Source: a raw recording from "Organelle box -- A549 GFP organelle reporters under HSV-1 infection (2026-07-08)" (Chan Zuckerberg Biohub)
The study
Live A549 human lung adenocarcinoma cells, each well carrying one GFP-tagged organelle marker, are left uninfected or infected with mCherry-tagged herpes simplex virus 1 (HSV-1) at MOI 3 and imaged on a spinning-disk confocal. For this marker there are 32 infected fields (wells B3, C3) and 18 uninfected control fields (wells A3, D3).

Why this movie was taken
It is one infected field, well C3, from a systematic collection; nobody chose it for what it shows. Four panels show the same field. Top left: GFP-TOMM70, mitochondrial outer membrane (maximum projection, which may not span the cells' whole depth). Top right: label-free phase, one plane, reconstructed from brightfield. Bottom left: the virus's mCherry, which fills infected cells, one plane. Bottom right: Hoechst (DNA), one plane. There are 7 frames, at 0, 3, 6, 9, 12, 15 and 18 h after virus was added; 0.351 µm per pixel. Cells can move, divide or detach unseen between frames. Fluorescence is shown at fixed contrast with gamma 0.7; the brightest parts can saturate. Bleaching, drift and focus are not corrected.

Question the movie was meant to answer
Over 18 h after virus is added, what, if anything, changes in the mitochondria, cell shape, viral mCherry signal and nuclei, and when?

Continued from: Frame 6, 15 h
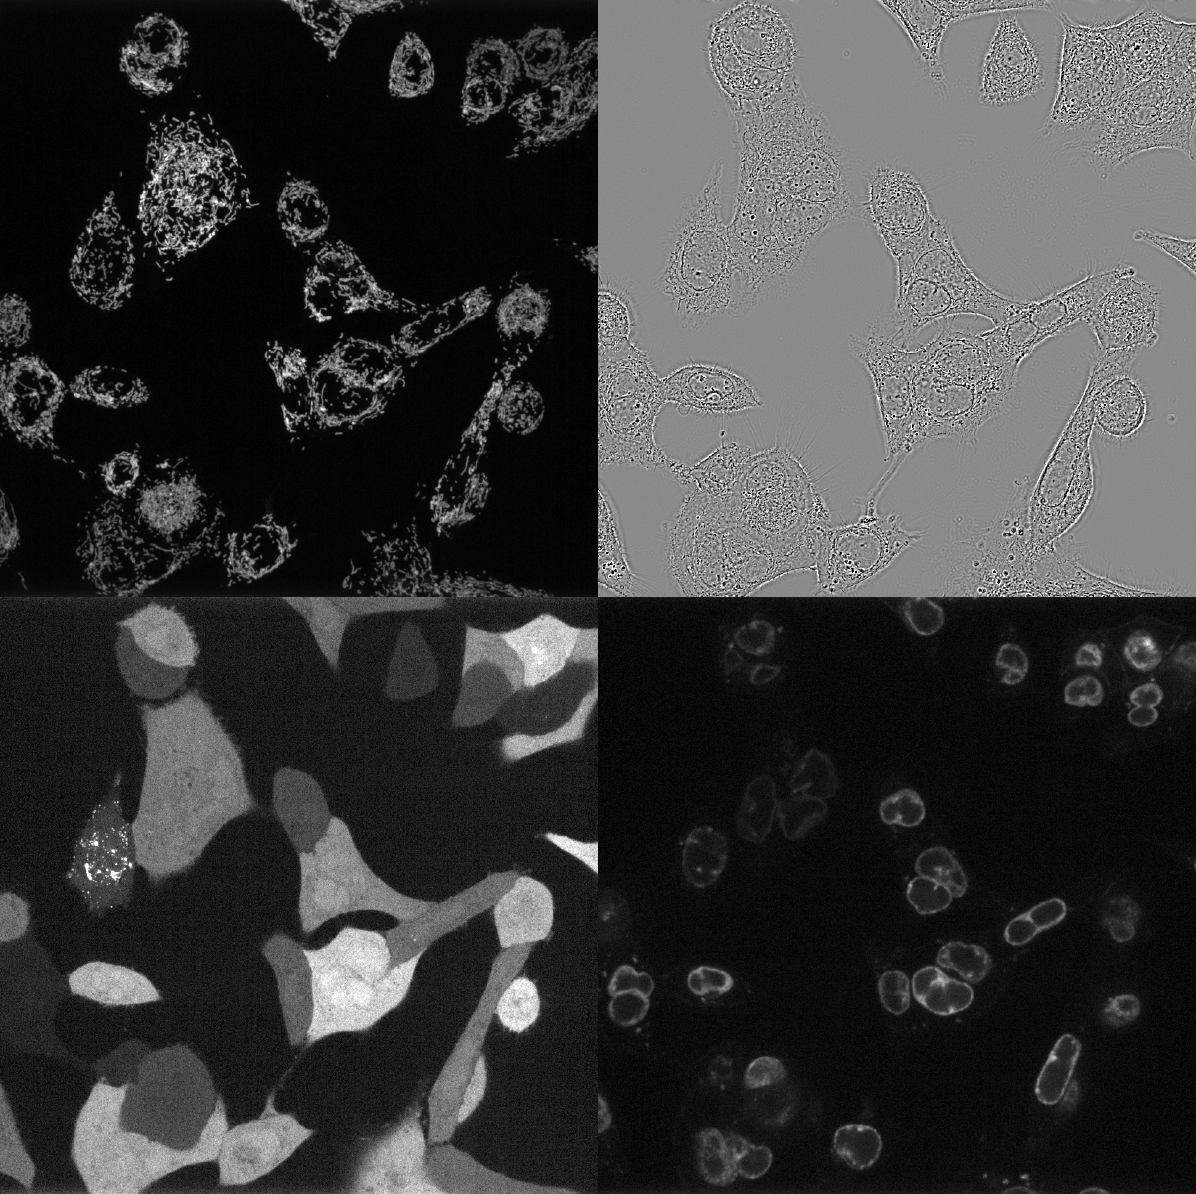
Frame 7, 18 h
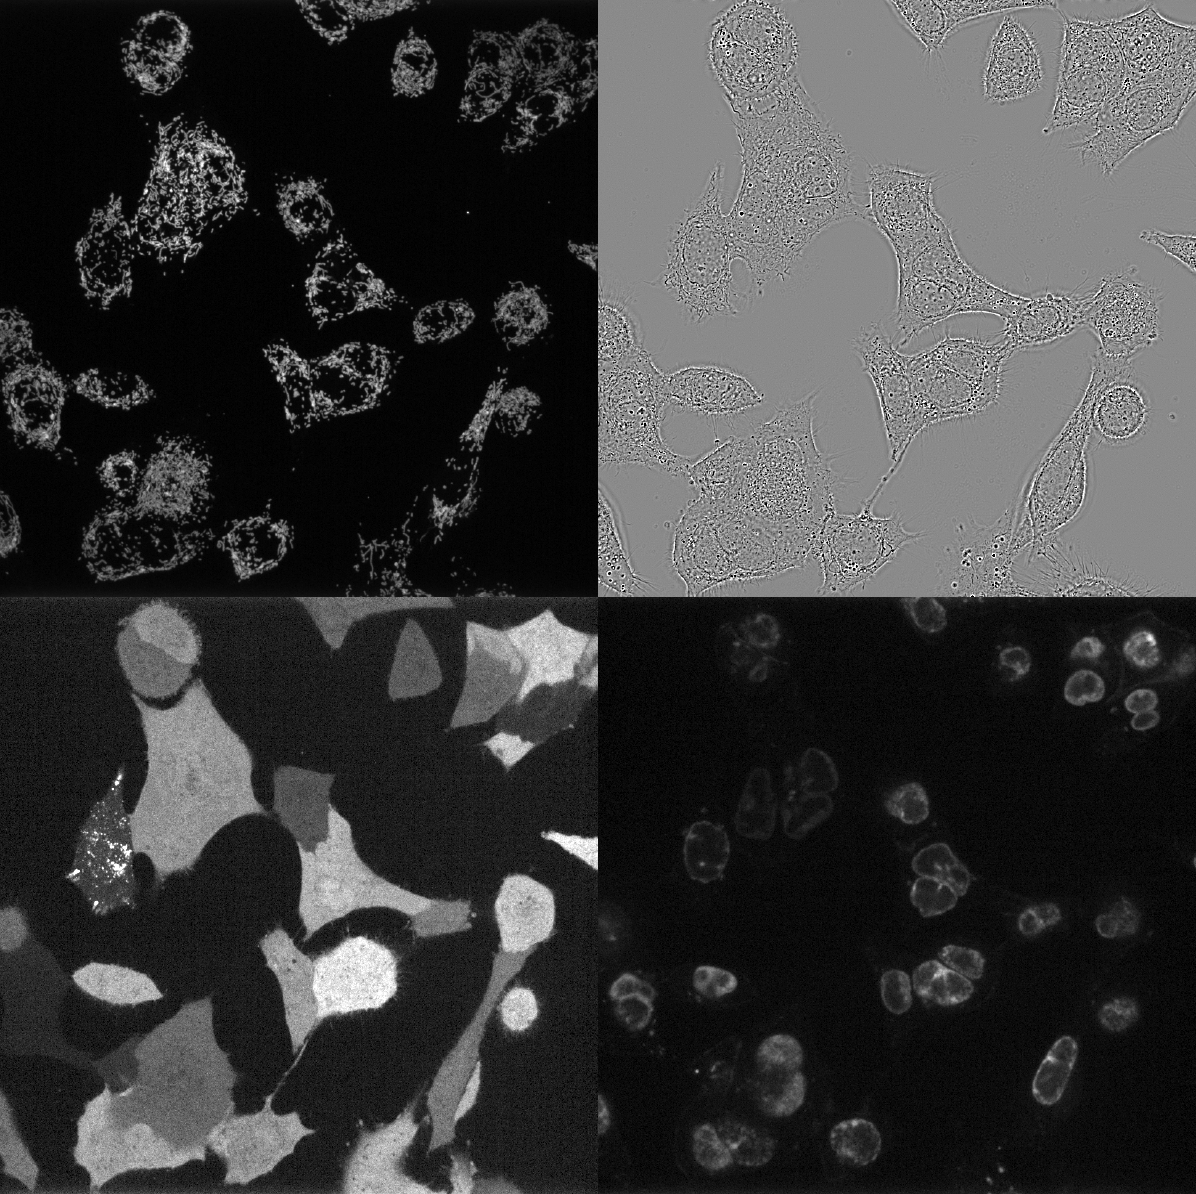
Infection is now mainly late, uneven gene expression. Late starters keep accumulating viral mCherry: the triangular cell, the dimmer top-left cell and the brightest cell's left neighbour all roughly double or more, while several early bright cells have levelled off or dimmed slightly. Sharp steps still separate touching cells, so most have not fused.

Shape collapses locally, not across the field. The brightest central cell has contracted from about 940 to 590 µm² into a compact body fringed with retraction fibres. Its elongated neighbour has shortened to a stub, its mitochondria drawn in around a smaller nucleus, and bottom-right margins have also withdrawn; elsewhere cells hold or extend their margins, so covered area has not changed. Weakened adhesion and a remodelled cytoskeleton could explain the contractions, but cells remain attached without obvious lysis.

Mitochondria stay mostly short. In the contracted central cell they lie out toward the cell edge, so the shrinking cell did not gather them selectively around its nuclei. Hollow nuclei persist, but the late-starting lower-left cell, still spreading, has a large two-lobed nucleus filled with Hoechst despite rising mCherry. Its two lobes were probably there from the start, so they need not mean fusion; chromatin clearing and reporter level are again uncoupled.

A bright band again partly crosses the lower-right elongated nucleus, so the 15 h merging of compartments may have been a focal effect. Puncta have returned to the punctate cell's tips, consistent with mobile cytoplasmic structures.

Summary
HSV-1 uses the host nucleus to express and copy its genome; mCherry reports the resulting viral gene expression, while TOMM70 outlines mitochondria. No cell was positive at 0 h, and one upper-right cell was barely positive at 3 h. Before most cells showed reporter, mitochondria lengthened, from connected lengths near 11 µm at 0 h to 16 µm at 6 h, and cells began to retract or stretch. By 6 h, a few cells expressed mCherry and several nuclei had hollows and bright rims. By 9 h, most cells were positive at very different levels, about half of the nuclei were hollow, and some cells probably shared cytoplasm after fusion. Mitochondrial shortening began at 9 h and became widespread at 12–15 h, while most nuclei became Hoechst rims around dark interiors, probably because replication compartments displaced chromatin. By 18 h, late starters were still brightening and several early cells had levelled off. The likely sequence is mitochondrial lengthening and cell retraction, viral expression with nuclear remodelling, then mitochondrial shortening. Elongation before late fragmentation fits other HSV-1 work (PMC11045090).

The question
The movie answers this well for timing, within three-hour gaps. mCherry is absent at 0 h, marginal in one cell at 3 h, in a few cells at 6 h, in most at 9 h, and over almost four fifths of cell area by 15–18 h. Nuclear hollowing appears in several nuclei at 6 h and is widespread from 9–15 h, although single-plane Hoechst makes individual nuclei uncertain. Mitochondria lengthen at 3–6 h, begin shortening at 9 h and are mostly short by 15–18 h. Cells retract mainly between 3 and 9 h, covered area falling from 70% to 57% of the field; it then holds steady, with only local contraction. Three uninfected fields gained covered area, kept filled nuclei, had no mCherry and showed no comparable mitochondrial lengthening; their mitochondrial pieces shortened only mildly late. These changes therefore go with infection. A second field from this well followed the same course, and one from the other infected well retracted later and less. The Hoechst dimming also occurs without infection. What causes each change is not shown.

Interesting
1. The three-nucleus body probably arose by fusion between 6 and 9 h. The strongly tagged pair apparently absorbed the punctate cell's weakly tagged neighbour, and bright mitochondria then surrounded all three nuclei, suggesting that organelles mixed too. The lower-left pair, notched at 6 h and evenly filled at 9 h, is a second candidate. Confidence is moderate. Co-culturing cells with differently coloured mitochondria, with and without glycoprotein B deletion, would test this.

2. One cell formed mCherry puncta at 6 h, before visible diffuse signal; they multiplied and enlarged, and their distribution shifted between the nucleus and the cell tips. Other cells in a second field of this well also form puncta. They could be lysosomes degrading mCherry, reporter aggregates or viral assemblies. Confidence that they are largely cytoplasmic is moderate; their identity is unknown, and one plane may exaggerate their movement. Lysosome and capsid labelling with faster imaging would separate these.

3. Reporter level does not predict nuclear remodelling: a dim left-edge cell has hollow nuclei, while the brighter late-starting lower-left cell still has a filled, two-lobed nucleus at 18 h. Delayed infection or uneven viral programmes could explain this, but so could focus. Confidence is low to moderate. Z-stacks with ICP8 staining and viral-genome labelling would test it.

